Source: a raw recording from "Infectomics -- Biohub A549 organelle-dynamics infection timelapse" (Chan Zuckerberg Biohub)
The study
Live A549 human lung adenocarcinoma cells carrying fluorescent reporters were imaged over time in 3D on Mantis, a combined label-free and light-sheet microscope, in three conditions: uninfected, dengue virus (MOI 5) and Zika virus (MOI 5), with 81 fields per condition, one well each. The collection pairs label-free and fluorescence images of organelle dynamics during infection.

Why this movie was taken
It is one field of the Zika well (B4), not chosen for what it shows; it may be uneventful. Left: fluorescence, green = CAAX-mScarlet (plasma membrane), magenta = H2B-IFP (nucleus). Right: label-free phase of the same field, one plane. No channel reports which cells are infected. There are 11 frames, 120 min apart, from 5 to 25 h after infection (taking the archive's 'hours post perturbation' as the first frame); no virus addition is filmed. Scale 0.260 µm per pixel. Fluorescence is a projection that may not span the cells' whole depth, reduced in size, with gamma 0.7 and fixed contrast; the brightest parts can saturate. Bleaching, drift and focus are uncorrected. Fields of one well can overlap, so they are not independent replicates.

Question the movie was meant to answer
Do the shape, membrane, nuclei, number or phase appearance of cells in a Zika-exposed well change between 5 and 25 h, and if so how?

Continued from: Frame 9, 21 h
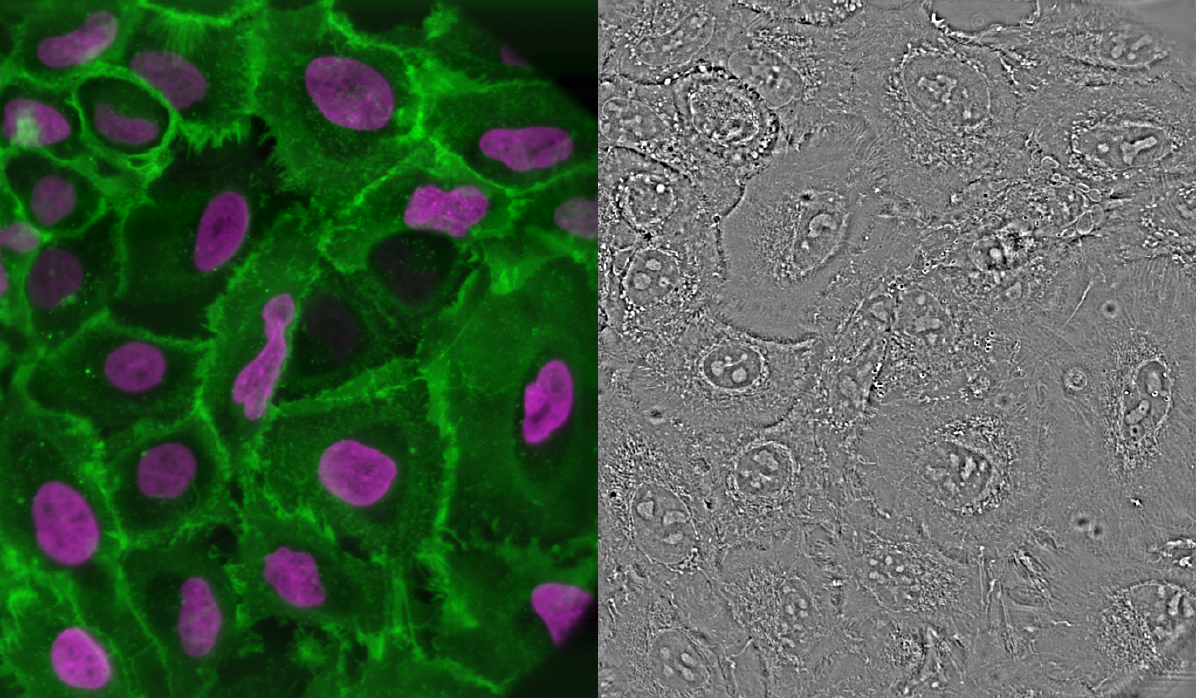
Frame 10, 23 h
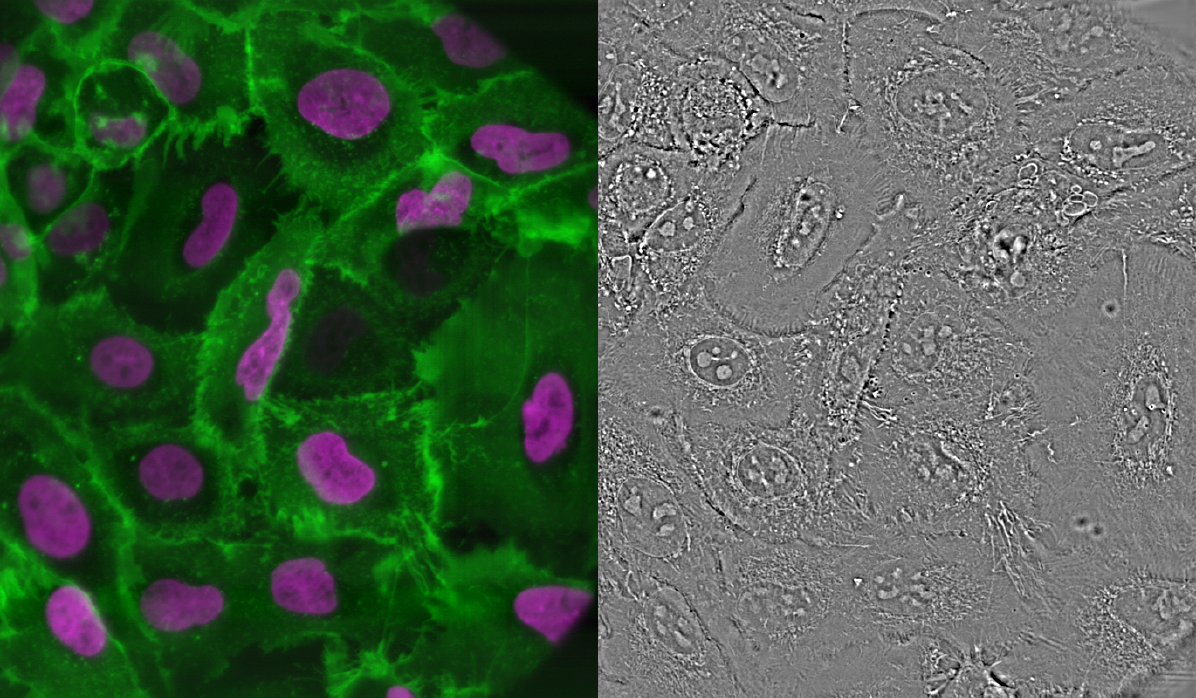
The lower pair of cells has probably become one. The membrane-rich border between their nuclei at 21 h is gone, and even CAAX-mScarlet crosses the space between them as one continuous sheet. Cytokinesis has therefore probably failed, with the cleavage furrow regressing, although fusion or overlap of two daughters is possible. The nuclei have smoothed and rounded, phase shows nucleoli in each, and cytoplasm covers most of the gaps around them.

The broad right-hand cell has pushed a lamella toward the dim daughters, probably overlapping them. Fine CAAX-mScarlet fibres splay from the lower corner of the central cell, whose nucleus has become kidney-shaped, probably under changing cytoskeletal tension.

The rounded upper-left cell remains compact and granular, with its nucleus pressed against one side and no separated chromosomes. Two hours without progress makes ordinary mitosis less likely; a large vacuole, an engulfed neighbour or early injury could displace the nucleus, but none is established.

Among the upper cells, the refractile clump persists and the ring-like vesicles have become sharper around the same neighbour's nucleus. These changes remain confined to a few cells, without field-wide cytopathology.

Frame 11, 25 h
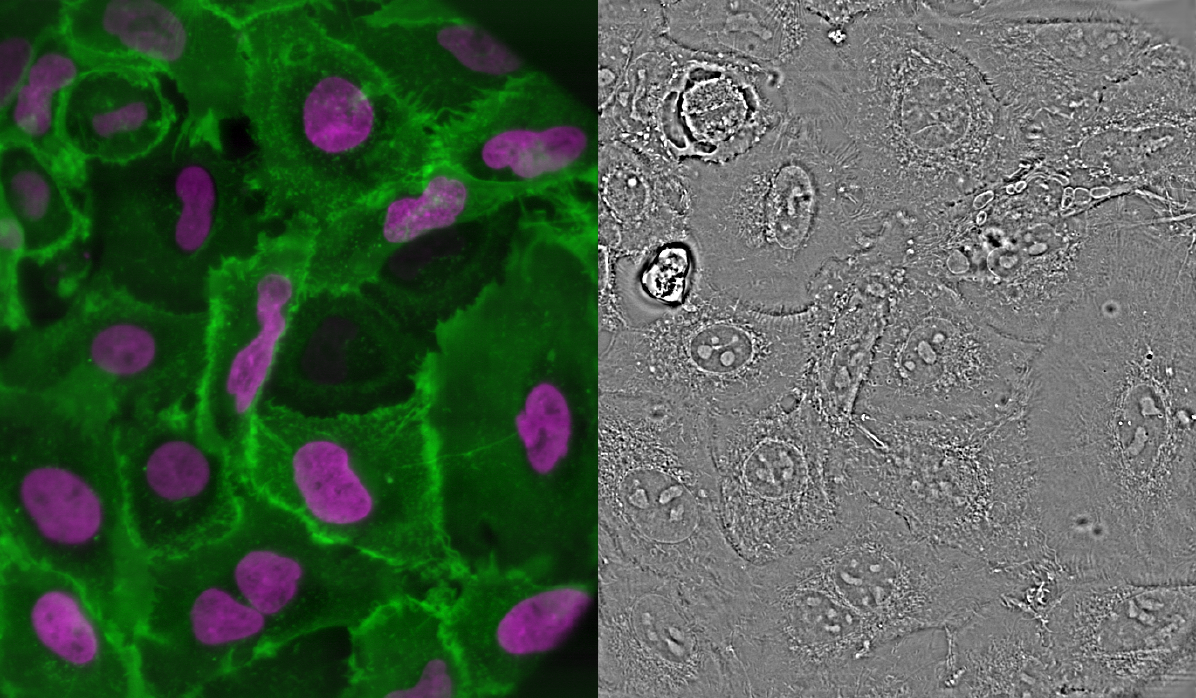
A second cell has probably died: in the crowded left group, a nucleus that still had clear nucleoli at 23 h has gone from its place, leaving a small gap, a shrunken, strongly refractile body and a few specks of H2B. That fits nuclear fragmentation, condensation and detachment, although its cause is unknown.

The rounded upper-left cell is now more refractile and ringed by crescent-shaped spaces, with its chromatin a bar across the middle. This could be delayed metaphase, but H2B is still no brighter. In entosis, a similar space surrounds the engulfed cell and the host nucleus is bent into a crescent [PMC7563411]; no separate host nucleus is evident here, so injury or enclosure by a neighbour remains a guess.

The two lower nuclei have drawn together until they touch, still with no CAAX-mScarlet border between them and organelles gathered around both. This strengthens the reading of one binucleate cell, though overlapping daughters remain possible.

Ring-like vesicles now surround much of the neighbour's nucleus among the upper cells. Most of the sheet is still spread, with clear nucleoli, so by 25 h the damage is local and cannot be attributed to Zika without an infection marker.

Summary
A549 cells maintain a loose sheet by balancing adhesion, migration, division and loss. From 5 to 25 h, lamellae spread across most openings and trailing cells left probable retraction fibres. A gap already open at 15 h roughly doubled by 17 h and had closed by 21 h.

The lobed-nucleus cell most likely divided by 9 h, when two crescents of chromatin appeared. The dim-nucleus cell gives the clearest division, with condensed chromosomes at 13 h and two equally dim interphase nuclei by 15 h. An upper-left cell probably entered mitosis at 15 h, but its outcome is unresolved; its broad neighbour probably divided unseen by 17 h. The lower field's large nucleus had given way to two by 21 h. A membrane border lay between them at 21 h, was gone at 23 h, and the nuclei touched at 25 h, suggesting a binucleate cell.

One upper cell probably died by 17 h, and a cell in the crowded left group by 25 h, leaving a refractile body with specks of H2B. Beside the first site, ring-like vesicles appeared in a surviving neighbour at 19 h and multiplied through 25 h. Most other cells stayed spread, with clear nucleoli.

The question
The movie answers partly: it shows changes in a Zika-exposed well, but cannot attribute them to Zika. Between 5 and 25 h the cell-free area fell from roughly a tenth of the field to about 1%. Visible nuclei rose only from about 19 to 22, and migration across the field edges makes this an unreliable measure of growth. Division persisted, and most nuclei stayed intact. In phase, abnormal vesicles and refractility were late and local (19–25 h), with two probable deaths (17 and 25 h).

Three fields of an uninfected well also closed their gaps and divided, and some held lobed, two-lobed or twin nuclei and refractile clumps, so these are not signs of infection. Ring-like vesicles were not evident there at 25 h. Two other fields of the Zika well lost more cells, with blebbing bodies and fragmented H2B from about 19–21 h, and kept open gaps; this field may therefore under-represent damage. These are single wells, with fields of different starting density. In other work, wild-type A549 cells stayed confluent for six days after low-dose Zika, while death at high dose was reported at 48 h [PMC7349056], so 25 h may be early. Lack of field-wide cytopathology here does not argue against infection. Replicate wells and a viral marker are needed.

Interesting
The lobed-nucleus mother produced daughters with lobed nuclei (11 h). One became a cloverleaf (15 h), then two joined lobes (19–25 h). Inherited chromosome imbalance, a weak lamina or cytoskeletal squeezing could explain this. I am fairly confident of the shape changes, not the cause. Lamin staining, chromosome counts and actomyosin inhibition would help.

The upper-left cell rounded at 21 h and lay within crescent-shaped spaces at 25 h, with a central chromatin bar. It may be in delayed mitosis, injured or enclosed by a neighbour; dividing cells can be engulfed in some epithelial lines [PMC5505699]. It may even be the cell seen in probable mitosis at 15 h. Confidence in any one is low. Full 3D stacks, faster imaging and tubulin or LAMP1 labelling could separate them.

The vesicle-filled neighbour could be digesting the dead cell or vacuolating itself. Zika can cause ER-derived vacuolation [PMC6971992], but one cell beside a death site cannot decide. ER, LAMP1 and viral staining would.

The border lost between the lower nuclei (21–23 h) suggests furrow regression or fusion after division. Confidence is moderate for binucleation and low for mechanism. Twin nuclei also occurred here at 5 h and in an uninfected field, so comparing binucleation rates across conditions with viral staining is needed to test any link to Zika.

